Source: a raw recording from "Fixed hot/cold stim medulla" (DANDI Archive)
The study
The authors image live larval zebrafish while the water flowing past them is warmed and cooled, and ask how neurons of the medulla represent hot and cold stimuli.

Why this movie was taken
It is one of many optical planes recorded one after another, each during its own run of the same temperature sequence. This is plane index 13 of fish 72 (5 days post fertilisation, nac -/-; Elavl3-H2B:GCaMP6s), aimed at the medulla; neighbouring regions may be in the field. The calcium indicator sits in neuronal nuclei: each small spot is a nucleus, brighter when its neuron is active. One grey panel, 0.893 µm per pixel, 171 frames of 6.3 s (15 raw frames averaged), 0-1068 s. Approximate temperatures: 24.6 °C at start; cooling to 19.6 (29-81 s); 24.6 by 108 s; 29.7 by 164 s; 32.9 by 228 s; cooling to 19.6 (320-415 s); 24.5 by 548 s; warming to 31.3 (628-665 s); 25.8 by 809 s; cooling to 19.2 (872-924 s); warming to 27.7 (972-1010 s); 25.7 by 1053 s; 28.8 at end. Averaging hides fast events; speckle is photon noise; contrast is fixed; motion, focal drift and bleaching are uncorrected. The view may be rotated or mirrored.

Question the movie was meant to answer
Does nuclear calcium signal change with water temperature, and if so when and where in this plane?

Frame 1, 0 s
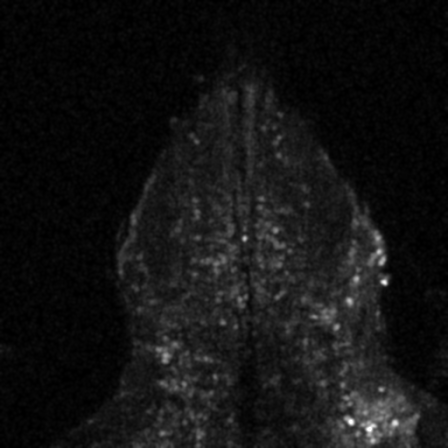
The medulla of this larva receives temperature information and helps turn it into swimming commands. Larval zebrafish generally regulate their temperature by changing swim rate and turning, using brainstem and forebrain circuits that include neurons mixing thermal and motor signals [PMC12151342]. Sensory neurons of the trigeminal ganglion (head) and of the body probably supply the input. Heat-sensitive TRP channels are plausible detectors of warming, since TRPA1 is heat-sensitive outside mammals [PMC4923899]; the detector of cooling is less clear, because TRPM8, the mammalian cold channel, is absent from the zebrafish genome [PMC4614861]. Firing admits calcium, which reaches the nucleus and brightens H2B:GCaMP6s slowly, so the signal lags and smooths spiking.

The two halves of the brain flank a dark midline and taper at one end, probably toward the spinal cord. Columns of nuclei lie beside the midline, while the darker lateral territories are probably neuropil, where axons and dendrites carry no nuclear label.

At about 24.6 °C, before the first cooling, most neurons look dim, and a scattered minority is brighter: one nucleus at the midline, several along one lateral margin, and a cluster at the broad end on that same side. The sides differ, but a tilted plane or uneven expression could explain this. One frame cannot separate ongoing activity from high indicator content. The coming cooling and warming will test which nuclei follow temperature, and whether they track its level or change.

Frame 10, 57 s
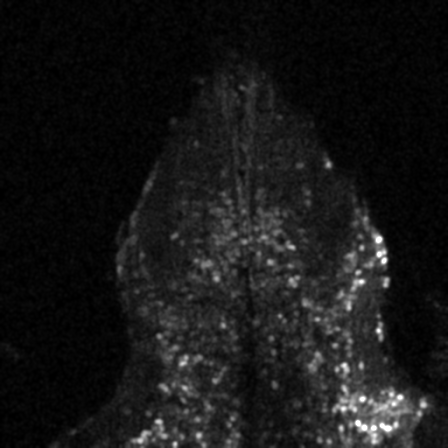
As the water cools from 29 s, a subset of hindbrain neurons becomes more active, which makes them candidate cooling-responsive cells. They brighten progressively from 38 to 57 s, after little change between 13 and 25 s: nuclei along the lateral margin, the chain just inside it, and the cluster at the broad end. Two marginal nuclei, well apart from each other, emerge from near-background by 50 s. Neurons at the broad end of the opposite half and some beside the midline also brighten, so the response is bilateral though uneven.

Falling temperature probably excites cold-sensitive afferents or releases these neurons from warm-driven inhibition; cooling-evoked swimming could contribute. Cold also alters indicator kinetics and calcium clearance, but that alone should not single out scattered nuclei while neighbours stay dim. Cooling is still under way, so level and rate coding remain inseparable.

The bright midline nucleus was gone by 13 s, but the plane shifted then, so I cannot call this reduced firing; 13–25 s is the better baseline.

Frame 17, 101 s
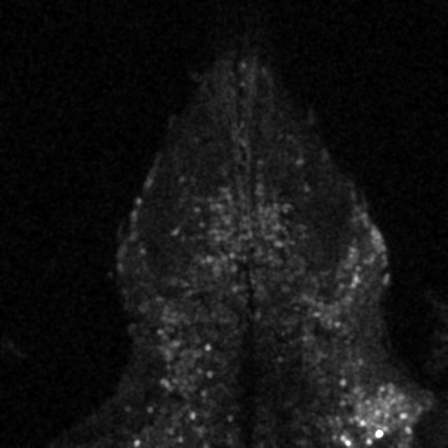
The cooling-responsive neurons keep building activity until near the end of cooling, then switch off quickly once the water rewarms. From 57 to 75 s, nuclei along the lateral margin, the inner chain and the broad ends of both halves brighten further, and more nuclei beside the midline join them. By 88 s, just after the reversal at 81 s, most have dimmed sharply, and by 101 s many are near background.

If the ramps are roughly linear, the water at 88 s (about 21 °C) was still colder than at 57 s (about 22 °C), yet these neurons were dimmer. That argues against pure cold-level coding or a direct cold effect on the indicator, and favours sensitivity to falling temperature, perhaps with inhibition by warming. Adaptation could contribute.

The plane at 88 s still resembles that at 57 s, so drift cannot easily explain the early drop; later focus is less certain. A few isolated nuclei stand out by 94–101 s, including one beside the midline, and are possible warming-responsive cells for the next ramp to test.

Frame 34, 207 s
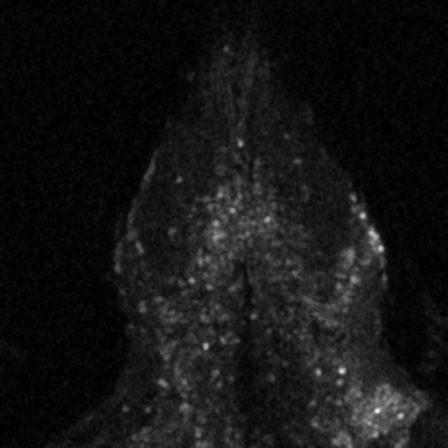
The hindbrain is answering warming sparsely: the broad population that responded to cooling stays largely quiet while the water holds at 24.6 °C, rises to 29.7 °C by 164 s, slips back to 28.7 °C and then climbs fast to about 30.6 °C. This supports cooling-driven activity that warming does not sustain.

Two neurons behave as if rising temperature drives them. One at the edge of the broad-end cluster, already very bright during the rewarming at 88-101 s, stays so to 119 s, fades by 138 s at steady temperature, is bright again at 151-170 s and is gone by 188 s. Another, just medial to the cluster, is weak until 157 s, very bright at 163-170 s, fades by 195 s while the water is still near 29 °C, and returns at 207 s as warming resumes. Both therefore seem to follow warming rather than warmth, although the plane also moves with temperature and could hide them between ramps.

Several lateral-margin nuclei are bright at 138-151 s and again at 207 s, but weak at 188 s; their on-off pattern could be focus rather than firing. I should not treat that whole margin as cooling-selective: it probably mixes response types, or holds tonically active cells. The inner chain and midline columns show no clear ramp with temperature.

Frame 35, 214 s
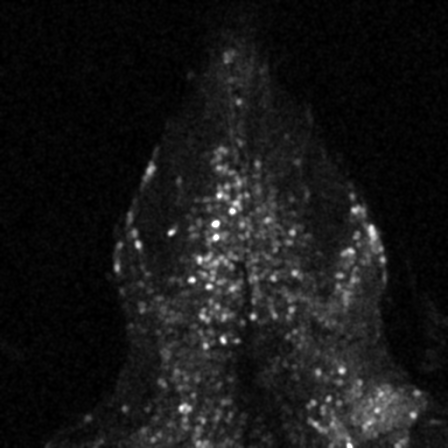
As fast warming carries the water past about 32 °C, many hindbrain neurons seem to become active together, within one 6.3 s step. Nuclei beside the midline brighten on both sides, most strongly in the half away from the broad-end cluster, and an isolated neuron in the lateral neuropil of that half lights up with them. Several were already visible at 207 s and brighten in place, which favours rising calcium. The paired nuclei medial to that cluster hardly change, so this is not a uniform brightness shift.

The plane also changed: the crescent by the inner chain disappears, one midline nucleus fades, and others appear along the midline and opposite margin. Some of the apparent recruitment, especially at the margins, is therefore probably focus.

Temperature was rising fast, about 0.2 °C/s, and gained about 1.2 °C in that step, but the similarly fast ramp that ended at 164 s at 29.7 °C evoked no such burst. Smooth encoding of warming rate is therefore unlikely. A heat threshold or a swim bout fits better; a bout could both recruit motor-related neurons and displace the brain. Persistence or recurrence in a matching plane would distinguish firing from focus.

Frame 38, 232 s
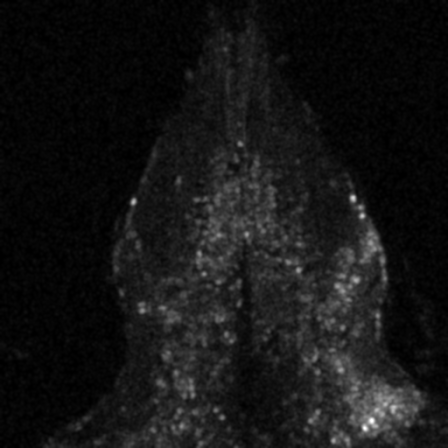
The abrupt hindbrain activation at 214 s was probably a brief burst that began to die away as warming slowed after 215 s. At 220 s, many recognisable nuclei beside the midline have dimmed in place, and an isolated neuron in the lateral neuropil of the same half has lost about half its signal. The inner chain and lateral margin instead stay bright or brighten further at 220 s, so they either fire later or are better resolved. One of the two brightest medial nuclei outlasts its partner, so decay differs between cells. A fall over 6-12 s fits slow nuclear calcium clearance after firing stops, and favours a swim bout or a transient response to rapid heating over sustained coding of heat level.

From 226 s the tissue itself is sampled differently: the midline cleft changes, and fine-grained, dim nuclei replace the bright ones. The later loss therefore cannot be read as silence, and focus may contribute even at 220 s. The few bright neurons in the broad-end cluster at 232 s are possible heat-responsive cells near the 32.9 °C peak, but the altered plane may simply have exposed them.

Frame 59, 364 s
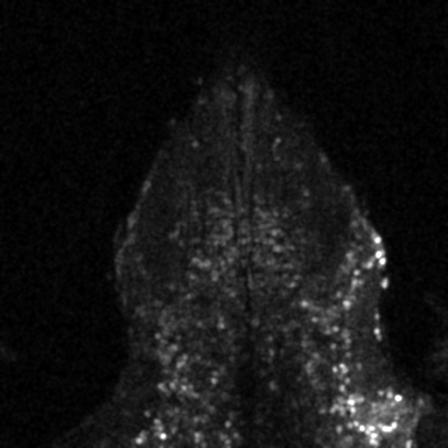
The second cooling re-engages the hindbrain population that responded to the first, strengthening the case for cooling-responsive neurons. Before it, from 302 to 320 s, the inner chain and both broad ends are fairly quiet. One neuron at the medial end of the chain flares first, from 327 s and strongest at 339 s, as it did at 31-38 s when the first cooling began; the broad-end cluster brightens by 339 s. By 364 s that neuron has weakened while activity spreads through the chain, the column toward the cluster, the margin and the opposite broad end. The midline columns change little, so recruitment is regional, with cells differing in timing.

The water drifted from 32.9 to 31.3 °C before cooling began at 320 s and was still about 26 °C at 364 s, warmer than at the start. Falling temperature, rather than cold itself, would then be the drive. The plane drifts slowly, which may add some cells, but the chain is recognisable throughout.

The bright cluster cells at 232 s persist at 251 s and fade by 320 s, as adapting heat responses or drift would predict. Some marginal neurons were already bright before cooling, supporting a mixed margin.

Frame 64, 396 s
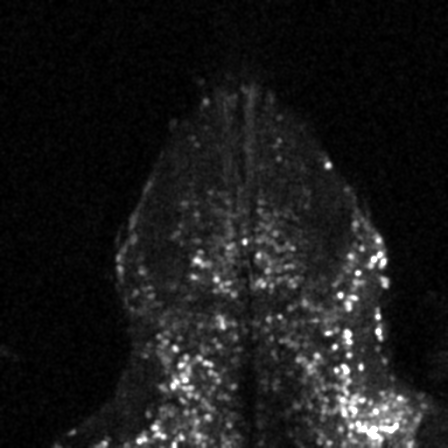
The hindbrain's cooling response is still building and spreading, now to neurons beside the midline that lagged at 364 s, so their earlier quiet was delay rather than unresponsiveness. Nuclei in the inner chain, its column and both broad ends brighten steadily. A midline neuron emerges at 377 s and stays bright, while paramedian clusters strengthen on both sides from about 383 s. A lone marginal neuron toward the tapered end lights up between 383 and 390 s. The neuron at the chain's medial end keeps fading, so some cells respond transiently while others accumulate activity.

The water fell steadily from about 26 to 22 °C. A steady fall alone would not obviously keep recruiting cells, so the late ones probably combine falling temperature with cold level, or integrate input over time; slow nuclear calcium build-up would also contribute. Slight focus change resolves some nuclei, but many brighten in place. The end of the fall at 415 s should separate these: if the water stays cold, level-driven cells should outlast rate-driven ones.

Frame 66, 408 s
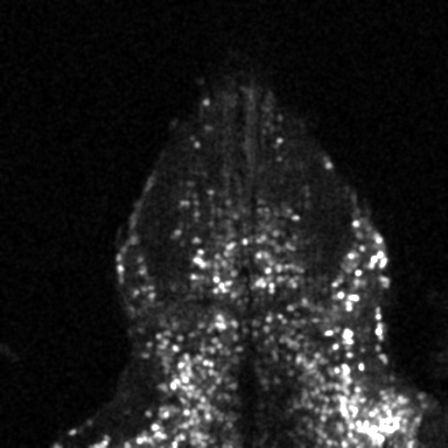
Near the end of cooling, the hindbrain's nuclear calcium signal climbs steeply but progressively, as an acceleration of its build-up rather than a sudden step. About a third of the responsive nuclei brighten markedly between 396 and 402 s, and nearly as many again by 408 s. Paramedian clusters in both halves, neurons flanking the midline toward the broad end, and both broad ends all gain, many in place, and one neuron at the upper end of the chain by the lateral margin more than doubles. Neurons already very bright in the inner chain change less, perhaps because they are near the display limit.

The water cooled from about 22 to 20.5 °C at an unchanged rate. Growing recruitment under a constant fall suggests that cooling adds to a cold-level drive, with thresholds crossed one neuron after another, or that inputs are integrated over time. The gradual rise distinguishes this from the one-frame burst at 214 s and argues against a single swim bout.

Focus also shifts slightly: new nuclei resolve toward the tapered end, while the lone marginal neuron dims; the midline neuron keeps its brightness. Some recruitment may be optical, but the plane is very similar across these frames.

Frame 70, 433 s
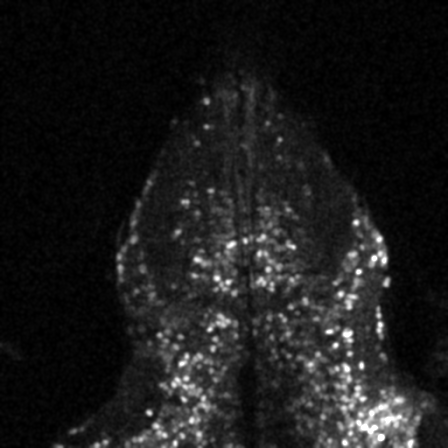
The hindbrain's cooling response peaks as the fall ends and then begins to subside although the water stays cold. Recruitment grows beyond 408 s to a maximum at 415 s, when cooling stops at 19.6 °C, and ebbs from 421 s. By 427-433 s, many paramedian neurons, the inner chain and both broad ends dim in place yet stay clearly visible. Small nuclei near the tapered end dim less, arguing against uniform dimming.

There is no rewarming here: the water still drifts slightly colder, to about 19.2 °C. A decline at constant or falling temperature cannot be loss of cold, so these neurons probably adapt or mainly signal the rate of cooling. After the first cooling, which was followed by fast rewarming, most of the response was gone within about 13 s of the reversal; here it takes roughly 20 s to fall by 40%. Indicator clearance is therefore not the limit, and the slower fade probably reflects adapting neurons that have not been actively shut off by warming.

A few paramedian neurons brighten as neighbours fade, perhaps with different timing, though slight focus drift may reveal them.

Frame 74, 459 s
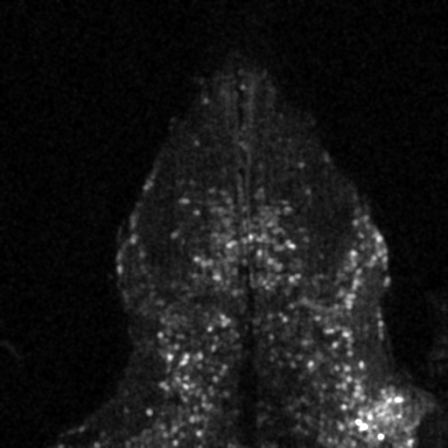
The hindbrain settles from its cooling response toward a sustained, weaker level while the water stays near 19 °C. From 433 to 459 s, many paramedian neurons, the inner chain and both broad ends dim step by step in recognisable nuclei, to about half of their 433 s signal above baseline. Some cells hold out: several in the broad-end cluster stay very bright, and the paramedian neurons as a group lose less than the broad ends.

Because temperature is nearly constant, and if anything still falling slightly, this is adaptation, or the decay of a response to cooling rate, rather than release by warmth. Activity still present 44 s after cooling stopped is hard to explain by slow calcium clearance alone, since the first response cleared in under 20 s, so the remaining cells probably keep firing, driven by persisting cold. The population thus seems to carry two signals in different proportions: a transient one for the fall and a more sustained one for cold.

By 459 s the plane has shifted a little: the crescent by the inner chain reappears and a bright chain neuron vanishes, so that last loss is partly focus. The small tapered-end nuclei have now faded too, so their earlier steadiness did not last.

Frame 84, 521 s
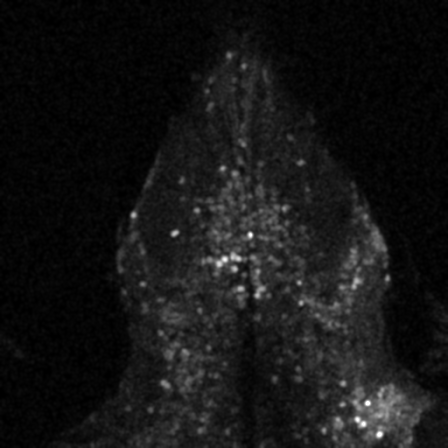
The hindbrain holds a steady cold-associated signal for as long as the water stays cold, then drops it soon after rewarming begins at 498 s. From about 465 to 496 s, at 18.9-18.4 °C, responsive neurons sit on a plateau near a quarter of their 415 s peak, in an unusually stable plane. That is a sustained cold signal, strongest beside the midline and in the inner chain. From 503 s the chain and both broad ends fade, losing most of what remained by 515-521 s. The water was then only about 20.5-21 °C, a temperature at which the same neurons were strongly active while cooling. Direction therefore matters more than level, and warming probably inhibits them. The plane moves somewhat by 521 s, so the last dimming is partly focus.

Rewarming also turns cells on. Beside the midline, in the half away from the cluster, a row of nuclei that was slowly strengthening through the late cold brightens in place at 509 s and stays bright to 521 s. An isolated neuron in that half's lateral neuropil brightens by 521 s, and the neuron at the edge of the broad-end cluster that was bright in earlier warming is very bright again from 509 s. This could be a response to the change of direction, or motor-related activity.

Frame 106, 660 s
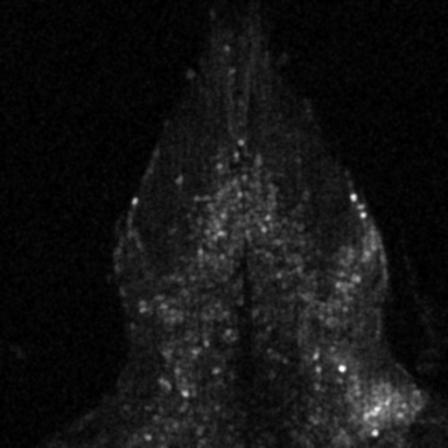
The hindbrain settles into a sparse baseline as the water recovers to about 24.5 °C, and the rapid warming from 628 s adds only a few active neurons. The paramedian row active at 521 s is already gone by 528 s, but the plane is moving, so focus may explain part of that loss. A string of midline neurons is bright around 540-565 s as rewarming ends. A pair at the inner chain's medial end then flares at 565-578 s; one of the two, the cell that flared at the onset of both coolings, stays active to 628 s at steady temperature, so it is not driven by cooling alone. It falls away at 635 s as warming begins, consistent with inhibition by warming.

Warming switches on other cells. A neuron in the upper chain flares at 635 s and subsides by 641-647 s; the neuron at the edge of the broad-end cluster, bright in earlier warmings, returns by 647 s; and the neuron just medial to the cluster, active at 163-170 and 207-226 s, climbs from 647 s to become very bright at 660 s, at roughly 30 °C. The recurrence makes the last two the best warming-responsive candidates so far. Marginal neurons are bright too, though similar ones were bright at 591 s, before warming. The chain is dimmer than at 565 s in a similar-looking plane, as expected if warming does not drive it. Up to 660 s the midline columns show no burst like that at 214 s.

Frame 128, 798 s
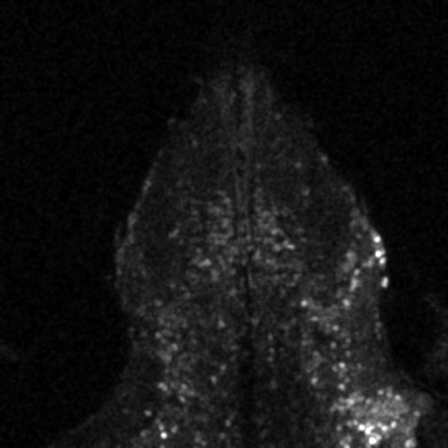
The hindbrain goes through a brief burst as fast warming ends, falls quiet in steady heat, and then begins a weak cooling-associated response. At 666 s, just after the ramp stops at 31.3 °C, about a fifth of the nuclei brighten within one step, including paramedian neurons on both sides and a partner of the bright cell medial to the broad-end cluster; most dim again by 672 s. Like the 214 s burst it comes near 32 °C with a shift of the plane, so a heat-triggered swim bout is plausible and focus contributes. The cell medial to the cluster is lost by 672 s although the water stays near 31.4 °C to 734 s, so it probably signals rising temperature rather than heat level.

Cooling starts only at 734 s. Responsive regions stay quiet to about 754 s; by 773 s the chain's medial-end neuron flares, as it did early in the first two coolings, and marginal neurons shine. By 798 s, at about 26.6 °C, activity extends through the chain, column and both broad ends. This cooling is about 0.6 times as fast as the second, in which the population likewise rose clearly only once the water had fallen 4-5 °C, to near 27 °C. The first cooling, starting from 24.6 °C, needed under 2 °C. Falling temperature therefore probably acts together with a level below roughly 27 °C, or with an accumulated drop.

The plane drifts gradually, with the midline and tapered end changing, so some recruitment, especially marginal, may be focus.

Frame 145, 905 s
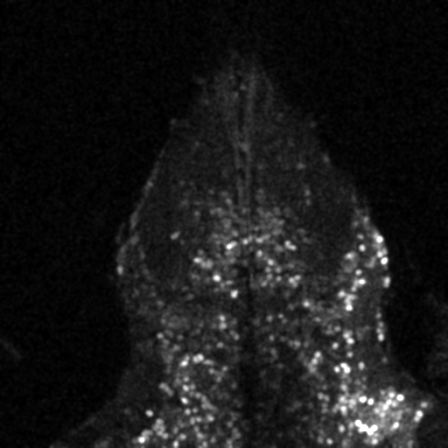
The hindbrain's cooling response relaxes once the fall slows, then returns strongly with the next rapid fall. From 817 to 854 s the chain, column and broad-end cluster fade although the water is still drifting colder, from 25.6 to 24.7 °C at only 0.025 °C/s. The level reached at 798 s thus does not sustain them, and a slow fall is too weak a drive. By 880-886 s, within 14 s of fast cooling from 872 s, the cluster, chain and opposite broad end are brightening. By 905 s paramedian neurons on both sides have joined, many in place, while the tapered end changes little.

The water was about 23 °C at 886 s and 21 °C at 905 s, so a fall of roughly 1 °C was enough for onset, starting from 24.2 °C. The prompt onset favours cooling rate as the trigger; the later, wider recruitment again suggests added cold drive, integration or swimming.

The chain's medial-end neuron rebrightened by 854-867 s during the slow drift, before fast cooling, and peaks at 880 s. It may be unusually sensitive to slight cooling, but it also fired at steady temperature at 565-628 s. The isolated neuron in the opposite lateral neuropil, bright at 214 and 521 s, is only modestly brighter by 905 s. Slight focus change may reveal some nuclei.

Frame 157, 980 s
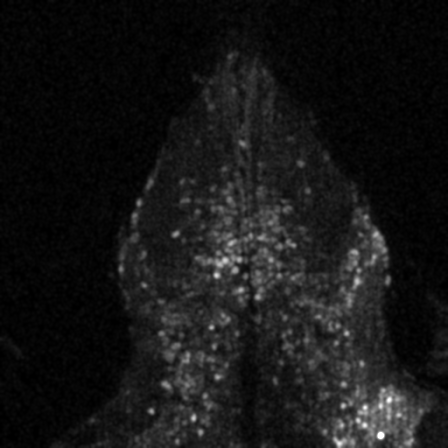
The hindbrain's cooling response fades to a sustained level while the water stays cold, then starts to collapse with the first slight warming. The inner chain, column and both broad ends strengthen to 917-930 s, then dim stepwise to about 955 s, many in place. The water was near 18.7-19 °C from 924 to 972 s, so this decline is adaptation, or a response to falling temperature running down, and repeats what followed the second cooling.

From 955 to 974 s the loss stops: responsive neurons hold about half of their peak, and the inner chain and the paramedian neurons, including a row spanning the midline, brighten again slightly. The isolated neuron in the opposite lateral neuropil climbs to a maximum at 967 s, in the cold, so it is not specific to warmth. These cells probably carry a sustained or slowly building cold signal.

By 980 s, 8 s into a slow warming that has raised the water less than 1 °C, the responsive neurons have lost almost half of that remaining signal, which points to inhibition by warming rather than loss of cold. One broad-end cluster neuron, bright in earlier warmings, is very bright, although it was already so in the late cold. The midline and marginal nuclei show that the plane has begun to shift, so focus could contribute to the last changes.

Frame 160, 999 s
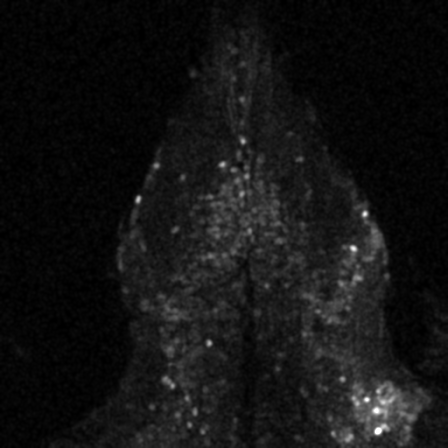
The hindbrain sheds its remaining cold-associated activity as warming speeds up, leaving a few bright neurons. From 980 to 986 s, paramedian neurons, including the row spanning the midline, and neurons in both broad ends dim in a similar-looking plane. The water was still only about 20-21 °C, so the prompt drop fits warming-evoked inhibition better than loss of cold drive, added to the adaptation already under way. The isolated neuron in the opposite lateral neuropil stays bright to 986 s and fades by 999 s, so shutdown times differ.

Against this decline, a neuron at the chain's upper end brightens abruptly at 986 s and stays bright to 999 s. The same neuron flared at 635 s, 7 s into the previous fast warming, which supports a response to warming onset, but it was also bright at 961 s in steady cold, so its selectivity is uncertain. The bright neuron at the edge of the broad-end cluster stays very bright, as in earlier warmings, and a second cluster neuron strengthens.

By 993-999 s the plane has shifted, exposing small nuclei along the tapered-end midline; the new marginal nuclei and some of the later dimming are therefore probably focus.

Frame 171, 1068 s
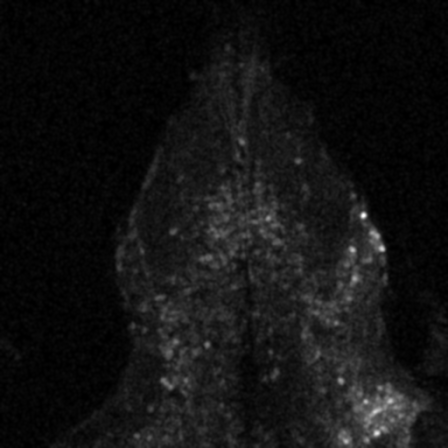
The hindbrain shows another brief, broad rise in nuclear calcium signal as rapid warming ends, then returns to sparse activity. At 1011 s, neurons flanking the midline, the inner chain, margin and broad-end cluster are brighter than at 999 s, but a plane shift makes the onset uncertain. Their dimming by 1018-1024 s, in a more similar plane, is better evidence of a transient. It is the third such rise at the end of a fast warming, after 214 and 666 s, this time at only 27.7 °C, so a fixed heat threshold is unlikely; swimming or rapid warming itself fits better. The brightest cluster cells fade too, as warming-responsive cells should.

During the slow cooling from 1027 s, a pair at the chain's medial end strengthens from 1030 s and remains bright to 1049 s, then drops by 1055 s, just after warming resumes, while several chain neurons also brighten at 1043 s. The medial-end cell has now been active in every cooling and quiet in most warming, but having also flared at steady temperature it cannot be called cooling-selective.

The final rapid warming recruits few neurons by 1068 s, supporting a predominantly cooling-biased population, though the cluster-edge neuron lights again at 1062 s, as in earlier warmings. The chain's upper-end neuron is weaker than at 999 s in a plane resembling that one, weakening its warming-responsive candidacy, although slow nuclear calcium could hide a late response.

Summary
The larval hindbrain receives temperature signals, probably from sensory neurons of the head and body, that help shape swimming. Here H2B:GCaMP6s reported firing slowly, as nuclear calcium. Activity was sparse at 0 s. Cooling recruited the inner chain, its column and both broad ends (38-75 s), and most of these cells dimmed within 7 s of rewarming (88 s). Warming left them mostly quiet until a brief paramedian burst at 214 s. The second cooling re-engaged them from about 339 s, spread progressively to paramedian neurons and peaked at 415 s, when the fall ended. With the water held at 19.6-18.4 °C, the response decayed to a plateau near a quarter of its peak (about 465-496 s), then disappeared within about 25 s of rewarming at 498 s. Fast warming from 628 s added few cells before a weaker burst at 666 s. Slower cooling from 734 s gave a weak response by 798 s that relaxed by 854 s as the fall slowed. The last fast cooling recruited the population again (880-930 s); it adapted to about half in steady cold and collapsed from 980 s as warming began. A third brief rise appeared at 1011 s, and activity was sparse by 1068 s. Falling temperature drives most of these cells, with adaptation, a sustained cold component and probable inhibition by warming.

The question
Largely answered for the population. Nuclear calcium does change with temperature: each cooling activated the inner chain, its column and both broad ends, with paramedian neurons joining in the larger or faster falls. The best evidence is brightening in place at 57-75, 364-415 and 886-924 s. Rate and level can be partly separated: the decay at 415-459 and 930-955 s occurred in steady cold, a plateau persisted to the end of both cold holds, and it vanished on rewarming while the water was still near 20-21 °C, where the same cells had been strongly active during cooling. Another plane of this fish and a plane from another larva show the same peak, partial plateau and loss. Warming responses are few: a neuron at the cluster edge lit in most warmings (88-119, 151-170, 509-553, 647-660, 974-1011, 1062 s) and one medial to the cluster followed warming above about 28 °C (163-170, 207-226, 653-666 s). The brain shifts by up to about 7 µm in step with temperature change, and swimming was not recorded, so secure cell-by-cell tuning and motor signals remain open.

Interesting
1. The cold response has at least two parts, a large transient during the fall and a smaller signal that lasts as long as the cold, and warming of only 1-2 °C removes both. This suggests adapting cooling-rate input, weaker cold-level input and warming-evoked inhibition. Fairly sure at population level, because the plane was stable across the 452-496 s hold; test with cooling steps of different rates and holds, motion-corrected, with and without inhibition blocked.

2. Brief bursts came at or near the end of fast warmings (214, 666, 1011 s), but not at 164 s. In another plane of the same fish a similar burst came at 220 s but none at 666 or 1011 s, so they are not locked to temperature and are probably swim-related or arousal events. The isolated neuron in the lateral neuropil opposite the bright cluster joined the 214 s burst but was also bright at 69-75, 521 and 967 s, so it is neither heat-specific nor purely tied to the bursts. Low to moderate confidence, because focus also changed; test by recording tail movements in the same plane.

3. The broad-end cluster and lateral margin stayed brighter on one side at 0, 798 and 1068 s. This could mean lateralised activity, but tilt or uneven expression is at least as likely. Low confidence; test with volumetric imaging, an activity-independent nuclear marker and several fish.

